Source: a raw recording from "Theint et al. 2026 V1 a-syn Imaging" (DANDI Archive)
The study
Thy1-jRGECO1a mice were injected in primary visual cortex (V1) with alpha-synuclein pre-formed fibrils, which seed aggregates, or a control solution, then imaged awake through a cranial window over months. It asks how cortical alpha-synuclein pathology affects spontaneous and visually evoked activity.

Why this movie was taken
It is one of many recordings, not chosen for what it shows, and may be uneventful. The mouse is awake and head-fixed before a black screen, 5 months after injection; the file does not say which injection it got. Upper layers of V1, 200 µm deep. Left: fluorescence of jRGECO1a, a red calcium indicator (shown in grey) that brightens in neurons and their processes when they fire; it does not report aggregates. Right: same field, dF/F against each pixel's 30th percentile in this clip, black 0% to white +60%; faint flickering grain is photon noise. The clip covers 59.6 s in 150 frames, each averaging 4 raw frames taken at 10 Hz (0.4 s per frame), so faster events blur. Pixels are 1.1 µm. Frames were rigidly aligned; motion in depth remains, and bleaching is uncorrected. The view may be rotated or mirrored. No stimulus events are recorded.

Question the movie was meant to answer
Without patterned visual stimulation, which V1 neurons or processes show calcium changes, how often, and how are these distributed in space and time?

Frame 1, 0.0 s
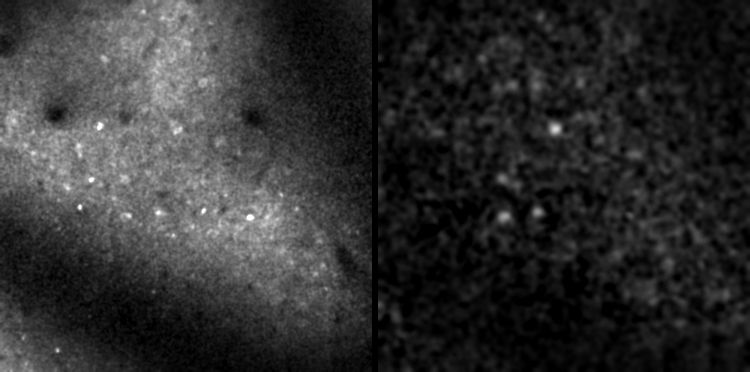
This is probably layer 2/3 of V1 in an awake mouse, where Thy1-driven jRGECO1a labels mainly excitatory pyramidal neurons. Thy1 lines express more strongly in layer 5 than in layer 2/3 [PMC6181368], so layer 5 apical dendrites probably cross this plane too. Spikes open voltage-gated calcium channels, and calcium binding brightens the sensor; as pumps and buffers clear calcium it dims with a half-decay of about 110–180 ms in anaesthetised Thy1-jRGECO1a V1 [PMC6181368], so one event may fill only a frame or two. Without patterned input, recurrent, thalamic and arousal-related drive normally keeps firing sparse. The recording asks whether such activity is altered months after injection, although neither the injection type nor aggregates can be read here.

Densely intermingled dendrites and axons probably form the hazy neuropil, with compact bright profiles embedded in it. Overlying vessels probably shade the broad dark bands, while small dark holes may be vessels in cross-section or unlabelled cell bodies.

At the outset the network is mostly quiet: about four compact profiles stand above their own baselines, and the neuropil shows no clear shared rise. These are probably small somata or cross-cut dendrites with elevated calcium. Several of the brightest profiles show little dF/F, so their steady brightness is not evidence of current firing; non-responsive jRGECO1a accumulated in lysosomes does this in mouse V1 [PMC4846379], though high expression or sustained calcium could too.

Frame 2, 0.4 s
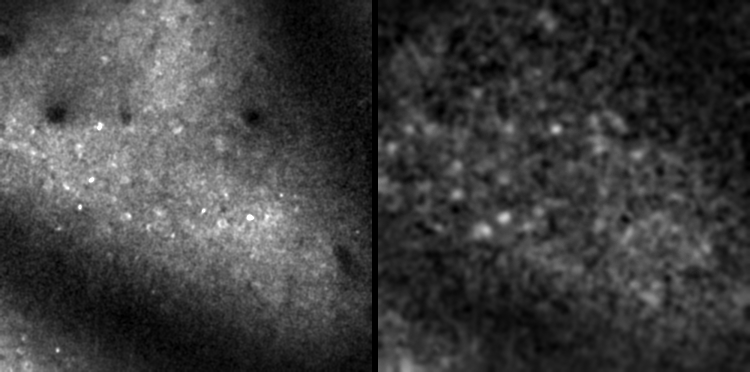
The local network seems to shift from scattered activity toward a shared rise: neuropil fluorescence climbs about 7% overall in one frame. The rise is uneven, from roughly 3% in the upper tissue to about 8% in the well-lit tissue near the elongated hole and about 16% in the corner beyond the vessel shadow. Such a rise would probably sum calcium in many fine axons and dendrites, driven by common synaptic or arousal-related input. The fixed fine structure still matches that of 0.0 s, so a large depth shift is unlikely, and the regional unevenness argues against a plain change in detection. One frame still does not establish a population event.

Individual elements do not change in step. Two of the initially active profiles stay elevated, consistent with renewed spiking, while a third loses most of its contrast within 0.4 s, as a brief transient would. A new profile brightens beside one of the persistent ones, with weaker ones elsewhere; whether neighbours belong to one neuron cannot be told here.

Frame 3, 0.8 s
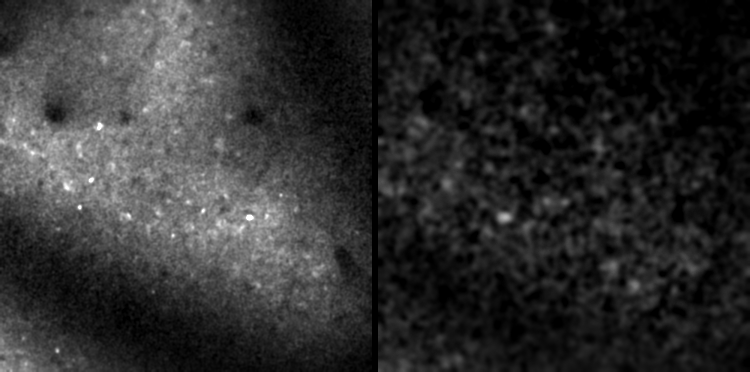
The shared rise ends within about 0.4 s, as neuropil across the field falls by about 7% toward baseline. A brief burst of common synaptic input could do this, with calcium cleared from many fine processes once firing stops; the sensor's short half-decay makes so quick a fall possible. The tissue's fixed structure matches between the high and low frames, so a depth shift and return is not needed to explain it, although a small movement cannot be excluded.

One compact profile from the adjacent pair remains clearly elevated, while its neighbour and the strong profile farther away lose most of their signal. The survivor has probably fired again, because a single transient should have largely decayed by now; the others look like ending transients. Their different time courses give no support for the pair belonging to one neuron. Elsewhere only a few weak spots remain, so clear activity is again sparse.

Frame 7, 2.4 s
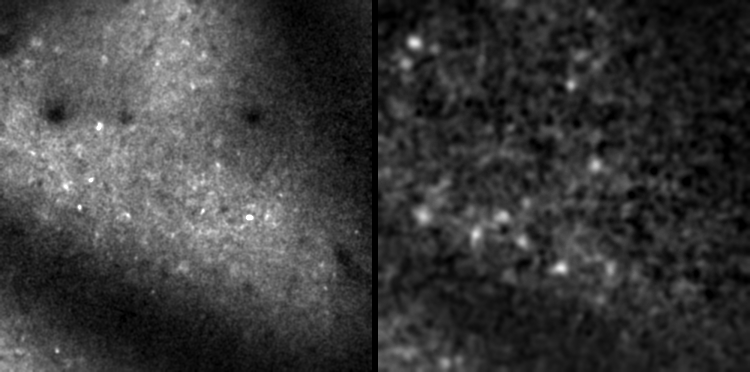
Local activity moves from near silence to a loose cluster of brief calcium events, as neurons or their dendrites fire within about a second of each other but not in unison. A few profiles lead at 1.2 s, roughly a dozen are elevated at 1.6 s, and different ones dominate at 2.0 s. Two neighbours in the well-lit band flash at 1.6 s and are lost within 0.4 s. Another nearby stays high through 2.0 s and is fading now, as renewed spikes or slow clearance would produce. A distant pair rises together and peaks at 2.0 s, but only one member remains clearly elevated, so a shared parent neuron is unproven.

The vessel-like holes stay fairly steady through 2.0 s while profiles switch on and off, which favours neural activity over depth movement. Probably a weak common drive raised firing probability, with recurrent input recruiting different cells. By now the holes soften and a faint, widespread rise appears, even in shadowed tissue, so movement may contribute to the newest weak spots.

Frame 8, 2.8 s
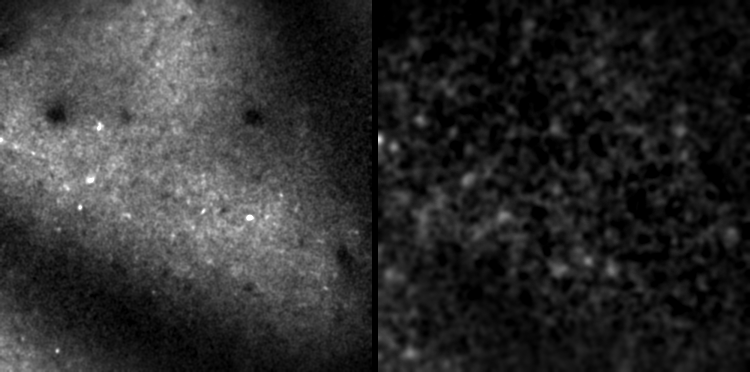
The loose cluster of calcium events subsides within about 0.4 s as most participating neurons or dendrites dim and the faint shared neuropil rise largely disappears. The pair far from the main cluster is lost, along with several profiles in the well-lit band. Three in that band remain weakly elevated, consistent with a few late spikes or slower calcium clearance. A brief, loosely shared drive ending would fit.

Steadily bright puncta, slightly blurred at 2.4 s, regain their contrast now, so the tissue probably moved a little around the previous frame. Because they sharpen while the active profiles vanish, the loss of those profiles is more likely calcium clearance than lost focus.

At one edge, a short row of bright beads appears, probably part of a dendrite or axon. It may have filled with calcium or just moved into the plane, as may another newly brighter profile nearby.

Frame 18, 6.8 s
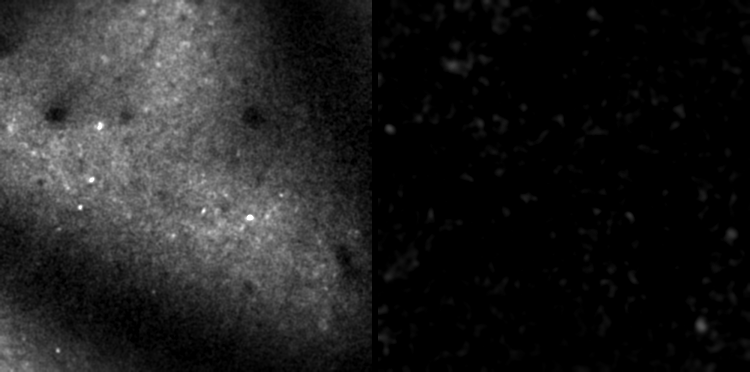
Local activity passes from a few neurons to others and then into quiet, so firing stays sparse and staggered rather than field-wide. At 3.2 s one profile low in the well-lit band flashes strongly, with another in the upper tissue. By 3.6 s a touching neighbour has joined the first, about 15 µm away. The two start about 0.4 s apart, which favours two cells over one neuron's processes. By 4.0 s both are fading while one distant profile strengthens. By 4.8 s that one has weakened and another has risen beside a small vessel-like hole; both are bright at 6.0 s, consistent with repeated spike bursts. At 5.2 s a profile near the elongated hole flashes for a single frame.

At 5.6 s steadily bright profiles smear along one direction and lose nearly half their contrast, so the brain was moving; the widespread rise and the active profiles' dip then cannot be read as purely neural.

By 6.8 s both strong events have largely faded and neuropil lies about 6% below its usual level, probably because common input waned and calcium cleared. Some residual movement may contribute.

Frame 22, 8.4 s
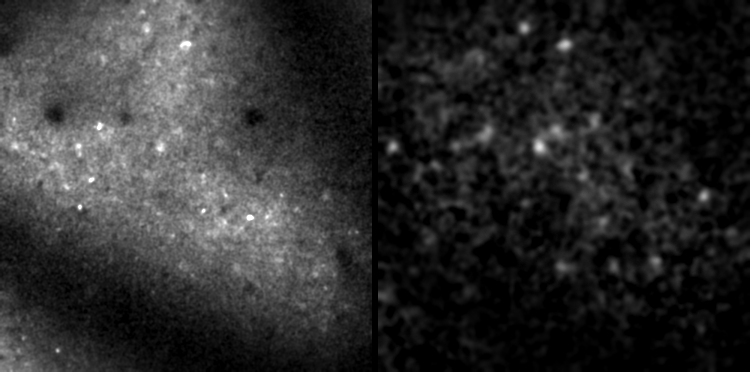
The local network leaves its quiet period as neurons or their processes activate in sequence, then a weak shared rise spreads through the neuropil. At 7.2 s one profile between the upper-field neuropil and the vessel-like holes flashes, and a second, crescent-shaped one begins to brighten. The first is lost by 8.0 s, when a different profile nearby is active. The crescent dips at 8.0 s and returns by 8.4 s, consistent with repeated spike bursts or a brief focus change; its shape might be cytoplasm around a sensor-poor nucleus.

In the well-lit band, another profile rises faintly at 7.6 s, peaks at 8.0 s and is now fading while its neighbours brighten, as staggered firing would produce. The neuropil climbs over about 0.8 s, mostly after the first cells, so common or recurrent input probably recruits many fine processes. The holes stay in place but vary in sharpness, so depth movement may still add to the rise.

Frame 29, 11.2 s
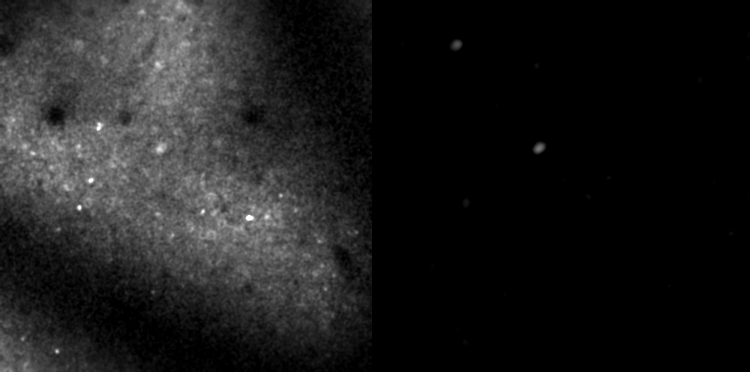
The weak shared rise gives way to staggered firing, and then one neuron or dendrite dominates. The crescent-shaped profile fades by 9.2 s as a neighbour of the small profile at the centre of the upper well-lit tissue flashes. That central profile, active at 8.4 s and weak at 8.8 s, rises again by 9.6 s and is strongest at 10.4 and 10.8 s. Such a long event probably needs repeated spikes, with calcium entering faster than it is cleared. A few weaker profiles above and below overlap with it, as loosely shared input could produce, though their onsets differ.

At 11.2 s the diffuse signal falls by about 12% in one frame, by a similar fraction in lit and shadowed tissue. Steadily bright puncta keep their brightness above the haze and the fixed structure stays in place, which argues against lost excitation, lost detection or a depth shift. A brief withdrawal of shared input, lowering calcium in many fine processes, fits better; in mouse V1 neuropil fluctuations are coherent over at least 200 µm [PMC5519560]. This is not silence: the central profile still stands out, and one toward the upper edge, active at 4–6 s, remains visible, while the weaker ones below have ended.

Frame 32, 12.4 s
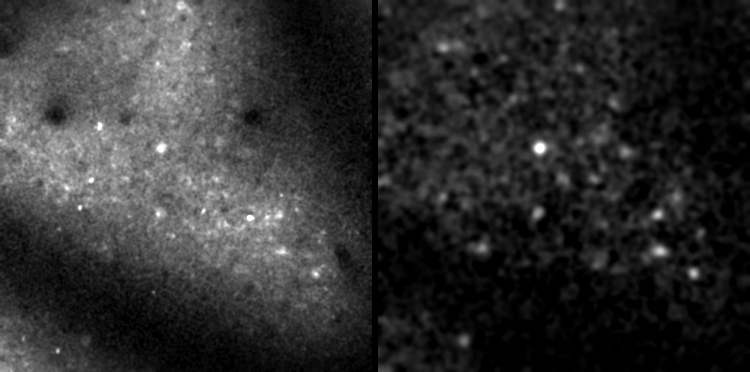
The central neuron or dendrite fires again, and a loose group then joins it. By 11.6 s its calcium signal had fallen to less than half of its 11.2 s contrast against the surrounding neuropil, a drop separate from the low diffuse signal that persists in that frame. It rebounds at 12.0 s, as a fresh spike burst would produce, and stays high at 12.4 s.

The neuropil also recovers by about 12% at 12.0 s and climbs a little further by 12.4 s, most in the upper and left well-lit tissue. Because steadily bright puncta barely change, returning shared synaptic input is a better explanation than restored detection. The activation that follows, with about fourteen profiles raised at 12.4 s, is among the broadest so far.

Near the elongated vessel-like hole, one profile is active at 12.0 s and two neighbours join by 12.4 s, as does another below the central profile. Toward the upper edge, two close profiles brighten. Staggered onsets suggest weak common or recurrent drive rather than one synchronous burst.

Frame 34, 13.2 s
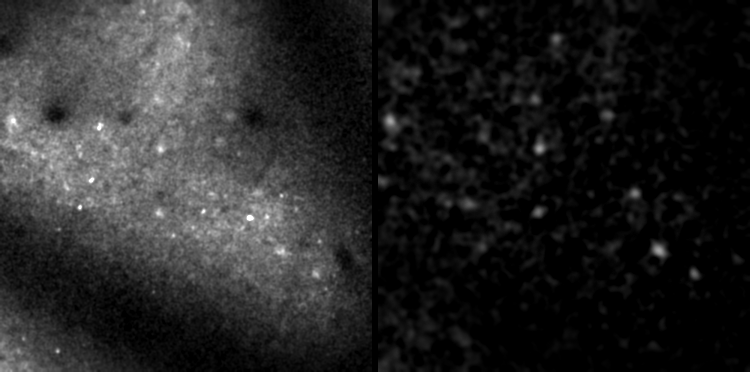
The central neuron or dendrite keeps firing for one more frame, then its calcium begins to fall as the loose group breaks up. It is still near its brightest at 12.8 s, so spikes probably continued until about then. By 13.2 s it is dimmer but still clearly above its surroundings, so some calcium remains or a few spikes follow.

At 12.8 s two neighbours in the well-lit tissue flash together and are nearly gone 0.4 s later. A short burst in co-driven cells or in one cell's processes would do this. Near the elongated vessel-like hole, one profile stays active across all three frames, while another disappears and weakly returns, as renewed spiking could produce. The profile below the central one also stays raised.

The neuropil falls by about 6% to near its usual level by 13.2 s, in lit and shadowed tissue alike. Steadily bright puncta do not fall with it, so waning shared input is more likely than lost detection. A profile at the edge brightens meanwhile, so activity is not silenced.

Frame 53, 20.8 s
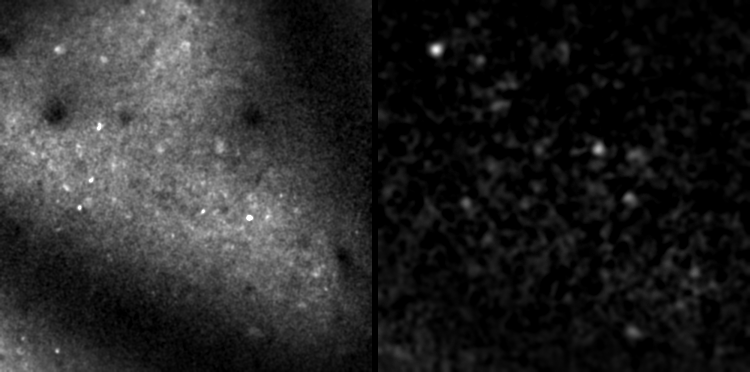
Two neurons or dendrites, about 70 µm apart, now fire on different schedules before sparse activity passes to other cells. The central one is nearly cleared at 13.6 s, just when the profile below it peaks. The central one then refills by 14.0 s, dips at 15.2 s, returns at 15.6 s and sinks into the neuropil by 17.2 s, ending about 7 s of interrupted bursts; it flashes again at 20.4 s. The lower one stays raised, with fluctuations, until about 16.4 s. Their mismatched time courses give no support for one cell's processes and fit separate cells under loosely shared drive.

At 16.0 s several profiles in the upper tissue rise together with the neuropil. Others then take over: one beside the small hole at 16.8 s, a strong one in the well-lit band from 18.0 to 18.8 s, and now one above the large left-hand hole and another toward the right-hand hole. Most last a second or less, as short bursts would.

At 19.6 s a diffuse rise of about 3% comes with almost no strong individual events, so common input may reach many fine processes without driving many cells here. It has largely gone by 20.4 s.

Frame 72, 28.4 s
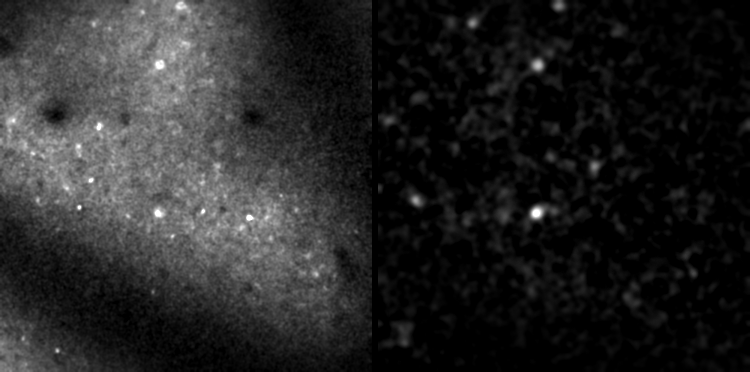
One neuron or dendrite in the well-lit band now fires in separate episodes; it is the same element, below the central profile, that was active at 12.4–16.4 s. It is strongly raised at 22.0–22.4 s, lingers weakly to about 23.6 s, returns briefly at 25.6 s and fires again from 26.8 to 28.4 s, when it is among the brightest. Fresh spike bursts, refilling calcium after quiet gaps, probably explain this, since steadily bright neighbours stay in focus throughout.

Below the right-hand hole, two profiles about 16 µm apart trade places: one is raised from 20.8 to 23.6 s, the other at 24.4–24.8 s and again at 27.2–28.4 s. This suggests separate cells rather than one cell's processes. In the upper tissue, different profiles dominate at 22.0 and 24.8 s, while the one active at 21.2 s returns at 28.4 s.

The neuropil rises more toward the right of the well-lit band at 22.0 s and more toward its left at 24.8 s, which fits shared input to regional groups of fibres. It falls by about 6% by 27.2 s while steady puncta do not dim, so waning input is likelier than lost detection. Several profiles remain active through that drop.

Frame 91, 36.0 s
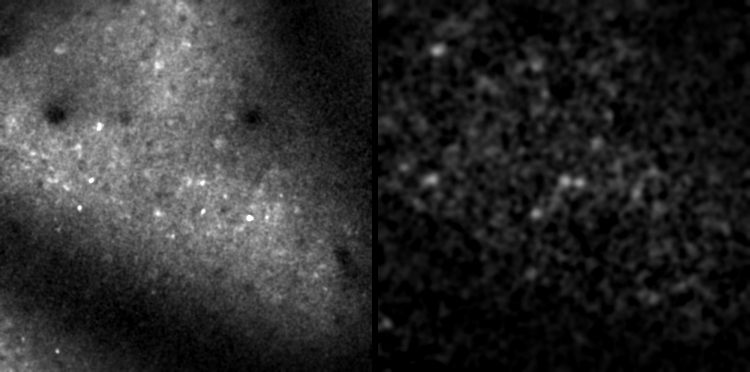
Firing stays sparse and passes between neurons or dendrites, with near-silent moments at 29.6 and 34.8 s. The episodic profile in the well-lit band almost clears by 29.2 s, rises briefly at 30.0 s, and is raised again from 32.8 s, peaking at 34.0 s and still modestly elevated now. The central profile of the upper well-lit tissue also returns, brightest at 33.6 s after about 13 s without a strong event, so these two elements overlap here. At 30.8 s another profile in the band rises strongly beside a steadily bright neighbour that does not change, and by 32.0 s it retains only a trace, as calcium cleared after a short, intense burst would.

The profile above the large left-hand hole, last active at 20.8 s, is raised from about 31.2 to 32.8 s, continues more weakly to 34.8 s and rises again by 35.6 s, which suggests renewed spikes. Others appear only briefly, including one near the elongated hole at 32.0 s.

Now two adjacent profiles rise in the well-lit band, from co-driven cells or one cell's processes. Neuropil rises by a few per cent, most in the well-lit band, while steady structure is unchanged, so modest shared input is plausible.

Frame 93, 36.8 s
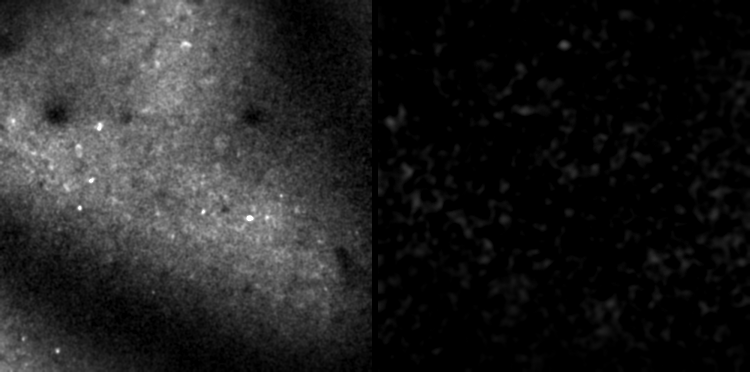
The loose group of active neurons or processes breaks up in stages as the shared neuropil signal falls. By 36.4 s the profile above the large left-hand hole and one below the adjacent pair have dimmed while steadily bright spots persist, consistent with short bursts ending. In the upper tissue one profile fades as its close neighbour brightens. Left of the pair, one profile stays raised and another joins it, so firing is still staggered.

The pair itself gives way to a short oblique streak near its left member, probably a stretch of dendrite or axon; it may have filled with calcium or come into focus. A small ring below a steadily bright spot is perhaps a soma with a sensor-poor nucleus.

By 36.8 s the diffuse signal falls by about 5% within 0.4 s, in shadowed tissue as well. Steadily bright puncta keep their brightness and position, so neither a clear depth shift nor lost detection is evident; a drop in shared input to many fine processes fits better, though its source is not recorded. Nearly all individual events have ended too, leaving one upper profile weakly above baseline.

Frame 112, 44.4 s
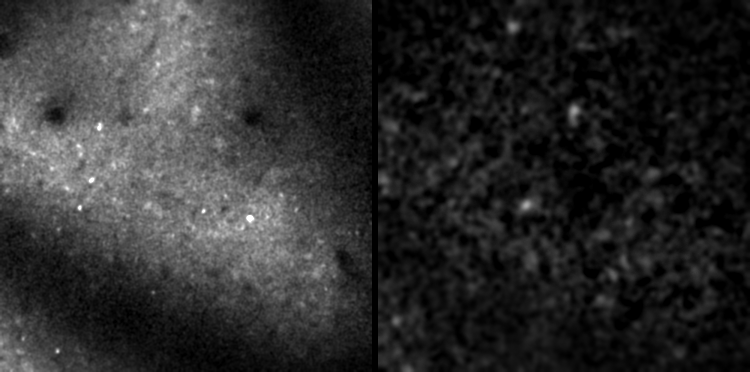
The network emerges from its low moment, and sparse firing again passes between neurons or their processes. The shared neuropil signal is still low at 37.2–37.6 s when the central profile flashes strongly, so one element can fire while diffuse activity is down. Neuropil is back near its usual level by 38.0 s, without a change in the steadily bright puncta.

The central profile fades after 38.0 s, stays indistinct through 42.8 s and is raised again at 43.2–43.6 s. A second, left of the right-hand hole, is strong at 40.8 s, weakens through 42.0 s, is lost by 43.2 s and is raised again now, with an elongated shape. Separate spike bursts, with calcium cleared between them, probably explain both. Others appear once, including a strong one low in the well-lit band at 39.2 s and a new one in that band now.

Neuropil around the small central hole and toward the upper left rises at 40.8 and 42.0 s, then falls back by 43.2 s. Its regional extent fits shared synaptic input to many fine processes better than a field-wide detection change, although uneven depth movement could contribute.

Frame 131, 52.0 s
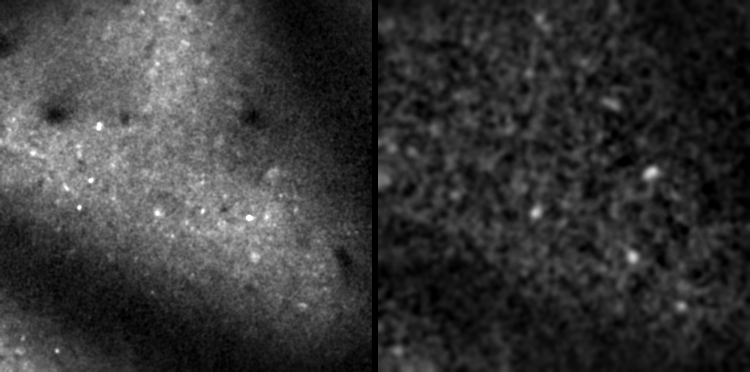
Sparse firing still passes between neurons or their processes, and the recurrent profile in the well-lit band, below the central one, returns twice. It flashes strongly at 44.8 s, fades through 45.6 s, is lost for about 6 s and is raised again now, as fresh spike bursts would produce. It lies just beside the profile active at 44.4 s, so these are probably different elements. A profile below and to the right of the right-hand hole is strong at 46.4–46.8 s; the one bright near there now is centred about 6 µm away, so it may be a neighbour or another part of the same cell. Other short events light up in the upper tissue at 46.4 s and in the upper tissue and band at 48.4 s.

At 49.6 s the diffuse signal falls and steady puncta blur slightly, so movement probably contributes there. At 50.8 s two neighbours about 26 µm apart rise strongly; one fades within a frame and the other over about a second, which favours two co-driven cells. Neuropil then climbs over three frames to about 8% above its usual level now, by a similar fraction even in the vessel shadow, as several separated profiles activate. Growing shared input fits this.

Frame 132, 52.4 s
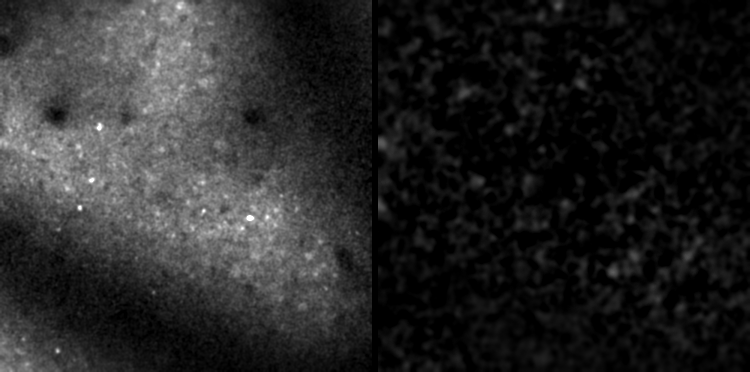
The shared activity that had built up over about a second collapses within 0.4 s. Neuropil falls by about 8%, by a similar fraction across lit and shadowed tissue, back to its usual level. The profile below and to the right of the right-hand hole, the two in the well-lit band and the weaker elongated one left of that hole all lose most of their signal together. With a sensor half-decay of 110–180 ms, little signal need remain one frame after spikes stop, so neurons released together from a common drive could look like this.

The vessel-like holes and steadily bright puncta keep their positions and show no clear change in sharpness, so a depth shift is not evident, though a small one cannot be excluded. The joint ending of separated profiles and neuropil is better read as brief shared input stopping than as lost detection. It does not mean lasting silence, because the fall only returns the network to its usual sparse state.

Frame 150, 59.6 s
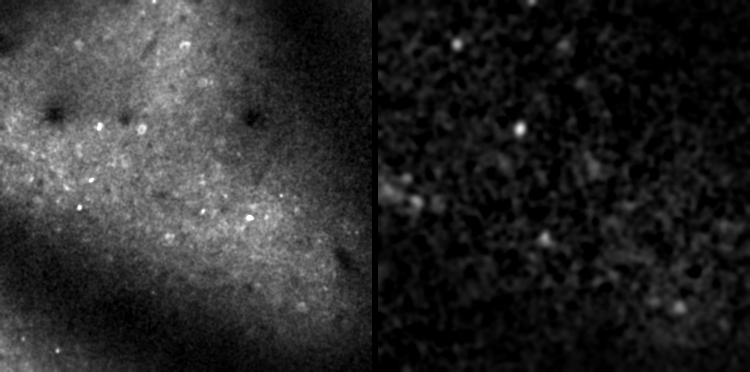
Sparse firing resumes, with neurons or processes taking brief turns. By 53.6 s one profile beside the small hole and another low in the well-lit band are raised. From 54.4 to 55.6 s a compact profile in the upper tissue, toward the right-hand hole, is raised, very strongly at 54.8–55.2 s; another low in the band also peaks at 54.8 s. The upper one is lost by 56.0 s and the lower one has weakened, while the holes and steady bright spots remain in focus, so bursts of about a second followed by calcium clearance fit better than movement. The recurrent mid-band profile below the central one is raised again and persists through 56.0 s, probably from further spikes.

Activity wanes by 58.4 s, leaving mainly one profile at the upper edge. At 59.2 s, and more strongly now, a ring about 10 µm across lights up near the small hole, probably a soma with a sensor-poor nucleus; it lies beside the profile active at 53.6 s, so they are probably different elements. The upper-tissue profile first active at 4–6 s also fires again. Several scattered profiles, including a short row at the left edge, join without a strong shared neuropil rise, so this looks like loosely timed firing, not a network-wide burst.

